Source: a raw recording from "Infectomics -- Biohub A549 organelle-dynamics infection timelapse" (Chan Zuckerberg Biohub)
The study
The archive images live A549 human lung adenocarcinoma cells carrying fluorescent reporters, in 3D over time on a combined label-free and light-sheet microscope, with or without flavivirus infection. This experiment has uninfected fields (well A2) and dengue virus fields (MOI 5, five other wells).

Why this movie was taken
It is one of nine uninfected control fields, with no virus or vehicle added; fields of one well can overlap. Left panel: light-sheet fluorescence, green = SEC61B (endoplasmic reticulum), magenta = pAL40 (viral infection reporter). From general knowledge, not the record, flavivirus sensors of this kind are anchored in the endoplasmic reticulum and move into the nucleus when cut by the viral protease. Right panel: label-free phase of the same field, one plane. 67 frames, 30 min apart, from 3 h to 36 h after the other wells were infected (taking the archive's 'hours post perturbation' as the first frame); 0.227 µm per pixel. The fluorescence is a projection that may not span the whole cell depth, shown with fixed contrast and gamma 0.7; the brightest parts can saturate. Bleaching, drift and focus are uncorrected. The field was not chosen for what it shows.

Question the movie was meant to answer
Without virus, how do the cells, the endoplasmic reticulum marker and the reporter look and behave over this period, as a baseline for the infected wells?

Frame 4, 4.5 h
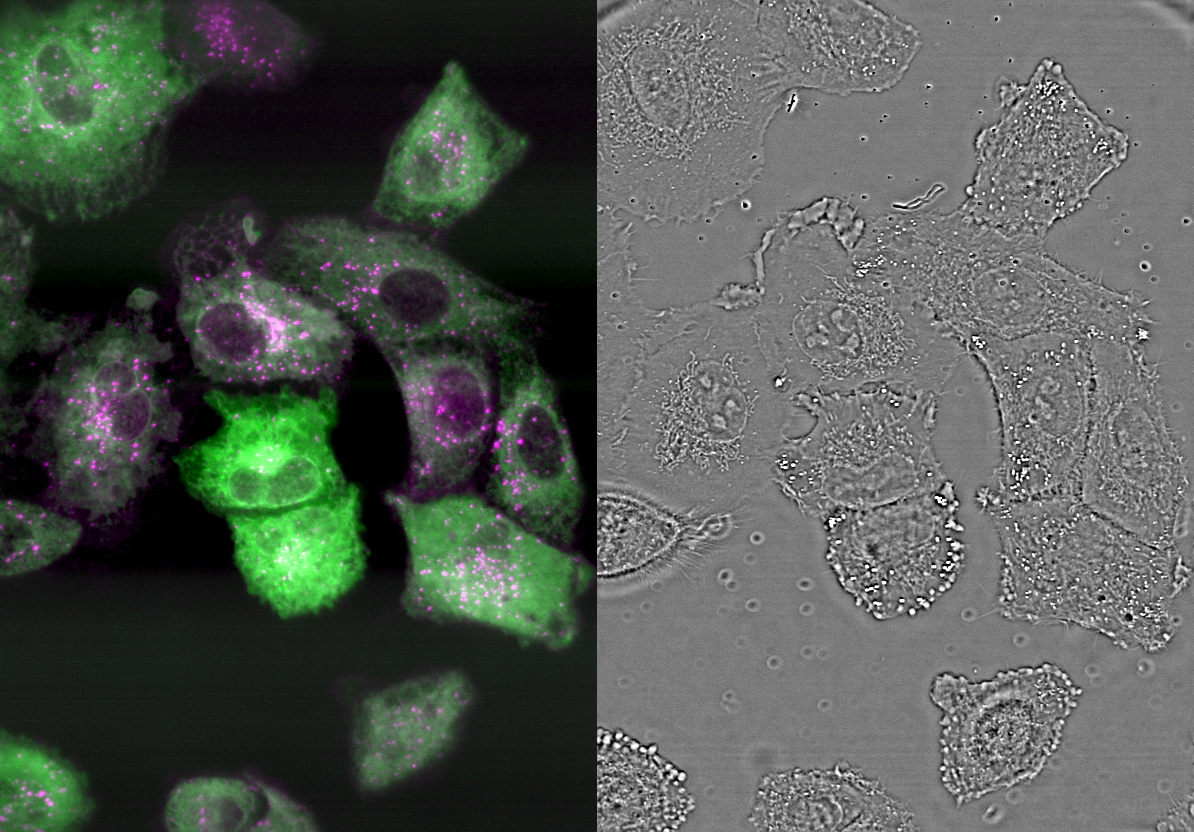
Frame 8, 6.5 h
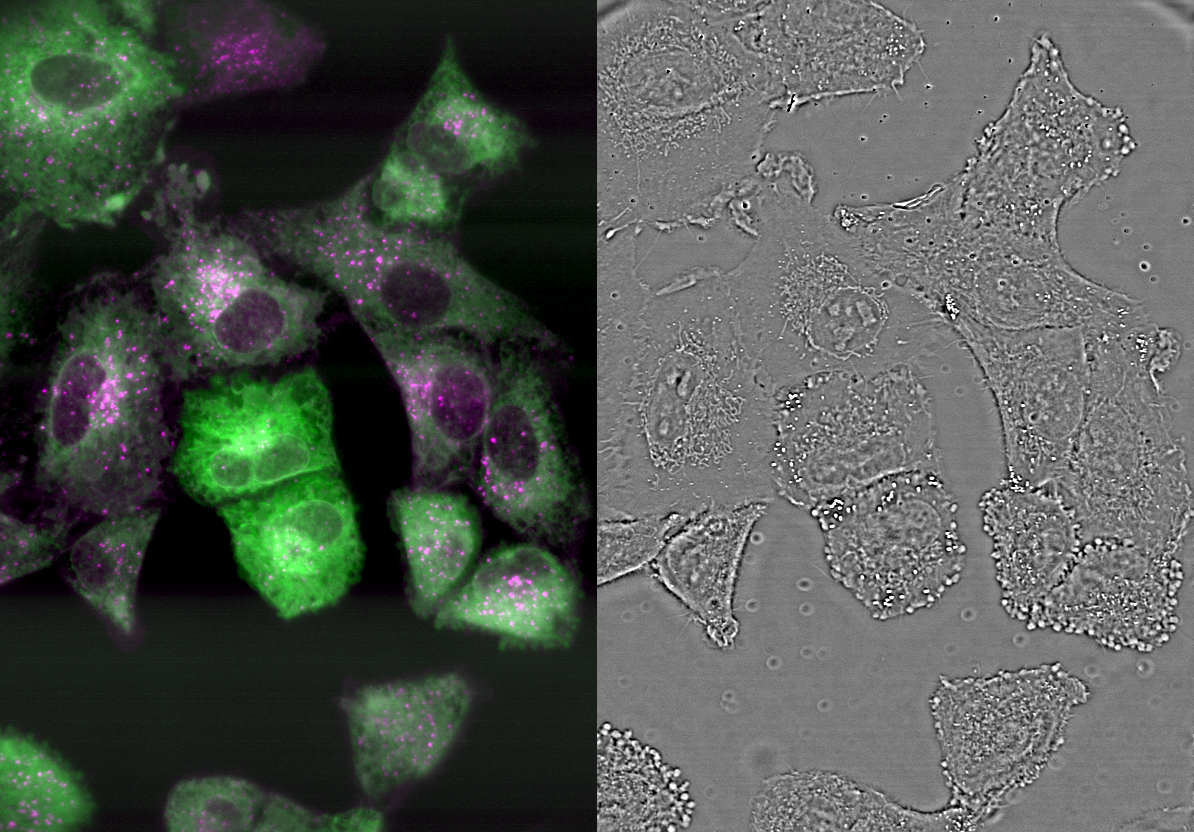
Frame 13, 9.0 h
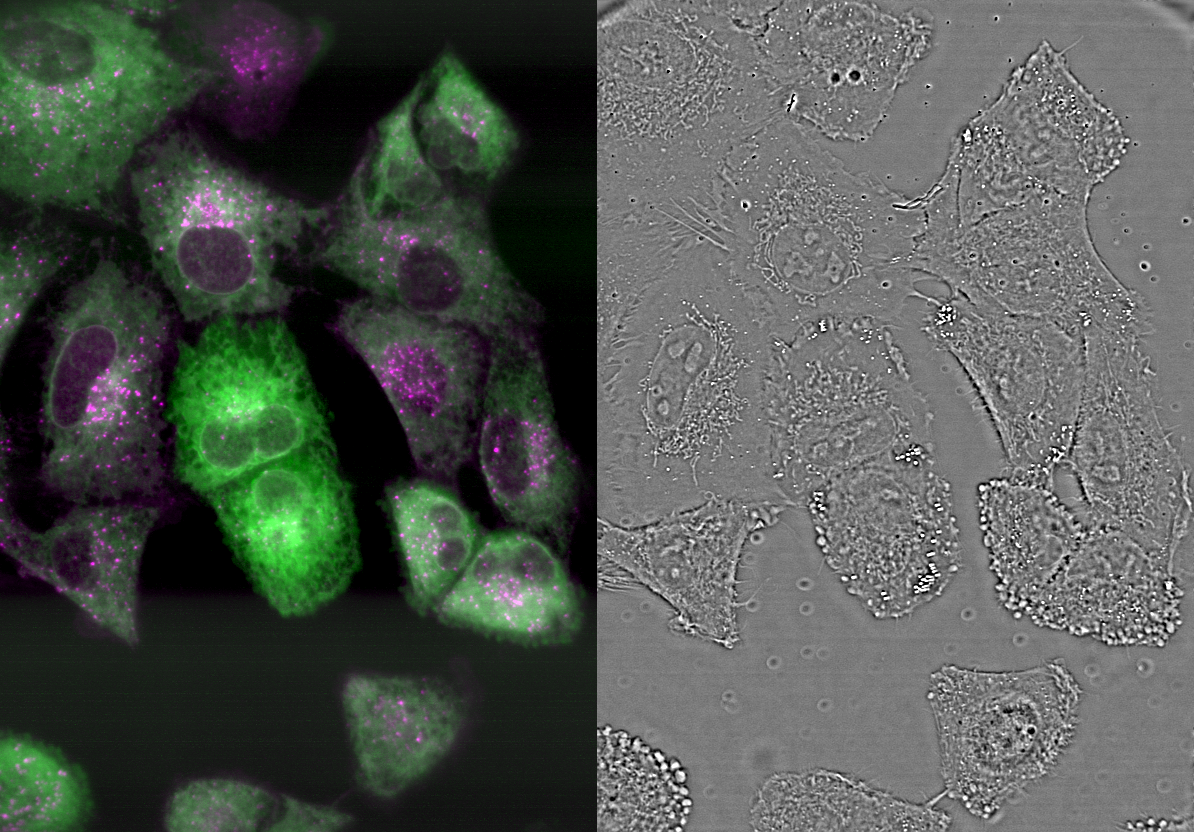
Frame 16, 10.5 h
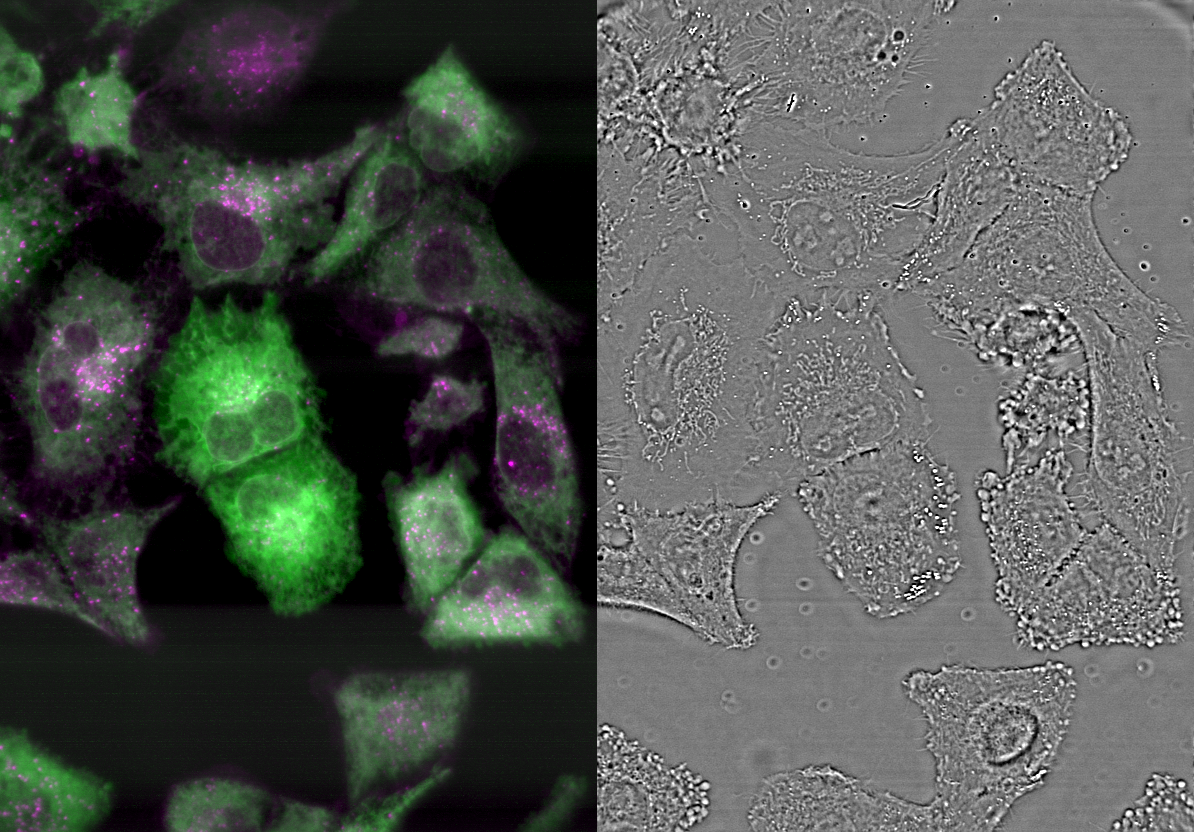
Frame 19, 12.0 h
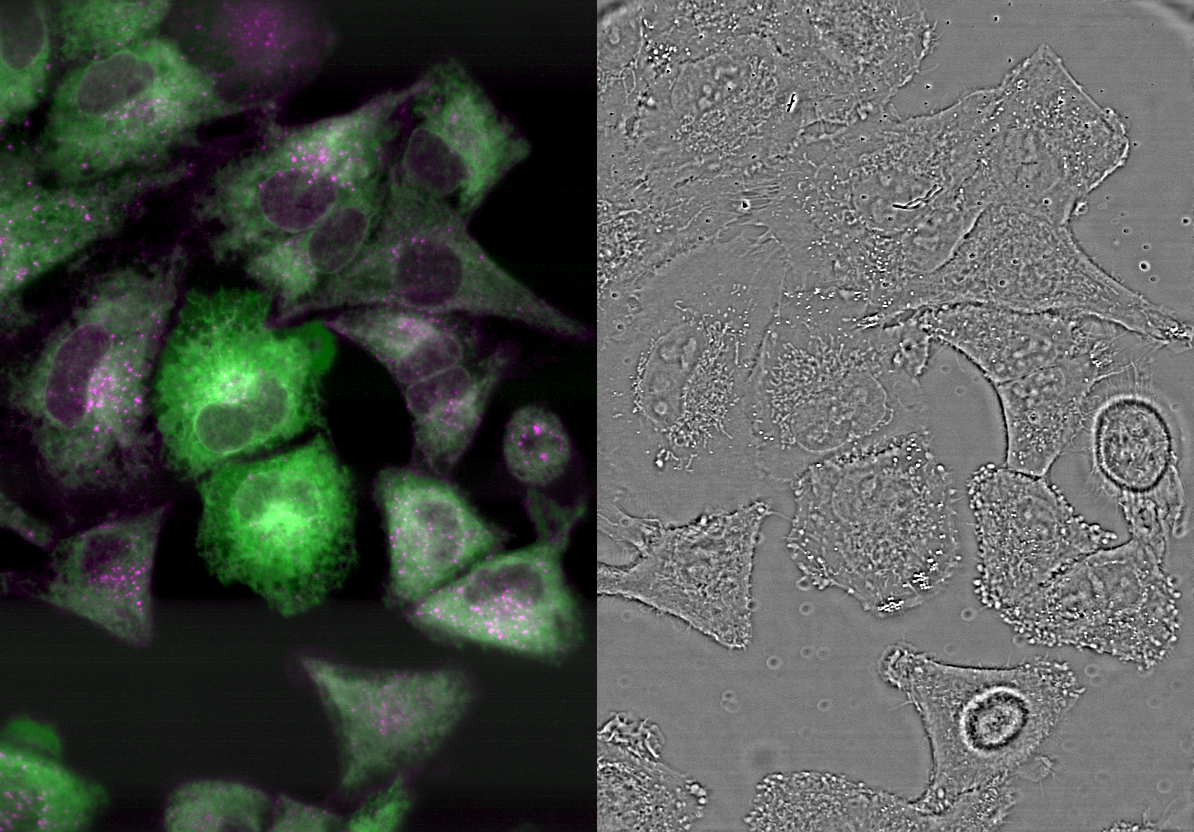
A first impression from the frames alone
Folded nuclei round up before mitosis, then folding returns in the daughters. Seen: the left cell's nucleus is indented or two-lobed at several times from about 5.5 to 15 h. It is smooth and large from about 17.5 h until it enters mitosis at 27.5 h, and its daughter folds again by 30 h. The upper bright cell is two-lobed from 4.5 h, heart-shaped at 16 to 17 h, and nearly round at 17.5 to 18 h before rounding at 19 h. The lower bright cell's nucleus is irregular or heart-shaped at 12 to 14 h and rounder at 15 h, before mitosis at 16 h. Established: nuclei grow through S and G2, which can take up slack envelope. Inference: lobing here may depend on cell-cycle phase, with surplus envelope after mitosis being stretched smooth by growth. The notes treat lobing as random and reversible and do not raise this order.

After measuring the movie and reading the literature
Nuclei are smoother before division than after
In one well of uninfected A549 cells, nuclei had smoother outlines in the last hours before division than the daughters had afterwards in 12 of 13 families measured, but the daughters were no more uneven than other nuclei of their small size, and about 7 of 25 cells were lobed or newly cleft right before dividing.

The reader's order is only partly there. Nuclei before division are smoother than those of their daughters, but not every nucleus rounds up, and some become cleft just before dividing. Several tests the idea needs were not or cannot be run here: no cell was followed from its birth to its own mitosis, and envelope area, volume, tension and cell-cycle phase are not visible.

In the main movie the upper bright cell goes from two lobes through a heart and a crescent to a roughly round nucleus. The lower bright cell is round before mitosis, but was oval first and lobed later. The left cell is mostly smooth for about ten hours, then shows a new cleft 30 min before mitosis; its daughter is lobed, smooth, then lobed. One daughter of the lower bright cell is mostly smooth.

Across five fields of one well, 24 mothers had median solidity 0.971 before rounding and 23 daughters 0.936; daughters were lower in 12 of 13 families. Even so, five of 23 daughters were smooth and only nine had a median below 0.93. The late rise within mothers is small: 0.010, 13 of 19 up, p=0.03, with 10 of 19 already smooth hours earlier.

By eye, about 7 of 25 mothers were cleft or lobed in the last one or two frames, which partly meets the reader's own refutation test. Four of them gained or enlarged clefts at the end. That resembles inward deformations reported for late G2 and prophase (PMC10338514, abstract only).

Size accounts for much of it. In 916 outlines solidity rises with area; daughters are about as uneven as other nuclei of their size (binned medians, no formal test), and mothers exceed size-matched nuclei by just 0.008 (p=0.07). Growth taking up slack envelope, in line with PMC10308086, is one cause. Against it, daughters enlarge from about 70 to 95 µm² across time bins with no rise in solidity. Dents made by the juxtanuclear centrosome/Golgi cluster, which is compact in G1 in RPE1 (PMC7290758), fit as well. Neither was tested.

Processing matters: outlines are 2D projections, in which tilt or overlap can look like lobes; a fixed dent weighs more in a small nucleus; mask smoothing and hole filling hide narrow clefts; and 20 outlines were dropped unblinded, including four low values from the left cell. These could produce part of the difference.

For the baseline: lobed nuclei occur without virus, so infected wells should be compared at matched nuclear size and time since division. What is left as new is a modest mother-daughter comparison in A549, in one replicate.

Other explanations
1. Dents made by the centrosome/Golgi/microtubule cluster, which loosens in S/G2. For: in several lobed cells the dent faces the bright juxtanuclear cluster; in RPE1 the Golgi is compact at the centrosome in G1 and spreads in S/G2 (PMC7290758). Against/untested: no centrosome or Golgi marker, facing not counted. 0.3 as main cause.
2. Cell spreading or crowding sets the shape. For: excess lamina area lets cell shape set nuclear shape (PMC10308086). Against: some daughters stay lobed for hours after re-spreading. Spreading was not measured. 0.2.
3. Uneven envelope reassembly after mitosis. For: several daughters are irregular within 30-60 min. Against: the left cell gains and loses lobes in interphase, and daughters are not more uneven than size-matched nuclei. 0.15 as main cause.
4. Random reversible lobing. Against: family and size trends. For: the left cell and lower bright cell are not monotonic. 0.1.
5. Projection or segmentation. A 2D projection can turn tilt, overlap or a rounder cell into apparent lobes, and a dent of fixed depth lowers solidity more in a small nucleus. This could produce part of the difference; by-eye lobes in high-contrast fields argue against all of it. 0.15 as main source.
6. The four late clefts are a separate prophase event. For: timing, and the abstract of PMC10338514. Untested: no chromatin or centrosome marker. 0.6 for those four.
The probabilities for 1-5 overlap because causes can act together.

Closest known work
Nearest opened: PMC10308086 (passages): excess lamina area relative to volume permits folds and many nuclear shapes, smooth when the lamina is tensed; it describes rounded nuclei immediately after mitosis. Same: slack-envelope principle. Differs: cell-shape model, not followed through division; here many daughters are not round. Left as new: only the mother-daughter comparison in A549.
PMC10338514 (abstract only, a check, not opened): inward nuclear shape fluctuations rise in late G2/early prophase and become instabilities near envelope breakdown. Same: late clefts. Differs: opposite in sign to 'round up before mitosis'; the abstract does not mention daughters.
PMC6726894 (opened, passages): HeLa-FUCCI nuclei flatten before G1-S. Same: shape depends on phase. Differs: height, not lobes.
PMC7290758 (opened, passages): Golgi/centrosome compact in G1, spread in S/G2 in RPE1. Differs: nuclear lobes not reported in passages read.
PMC13650492 (opened, but the word search returned only references; abstract seen): MCF10A wrinkles rise with density and geometry. Differs: no cycle alignment in the abstract.

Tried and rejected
Watershed tracking of the three named nuclei leaked into cytoplasm; those numbers are not used. Phase-halo detection of mitoses picked mostly cell edges. Automatic linking broke tracks and found one division, so divisions were picked by eye from sparse sheets and rapid or edge divisions are missed. The first segmentation run gave no output and the first statistics run crashed after printing per-cell values; a check is the completed run. Several main-movie nuclei are too low in contrast to measure and enter mainly by eye. Daughter strips that drifted off target were truncated. NOT RUN: a formal size-matched test for daughters (only binned medians compared), blinded scoring, counting which way dents face, birth-to-mitosis traces, infected wells.

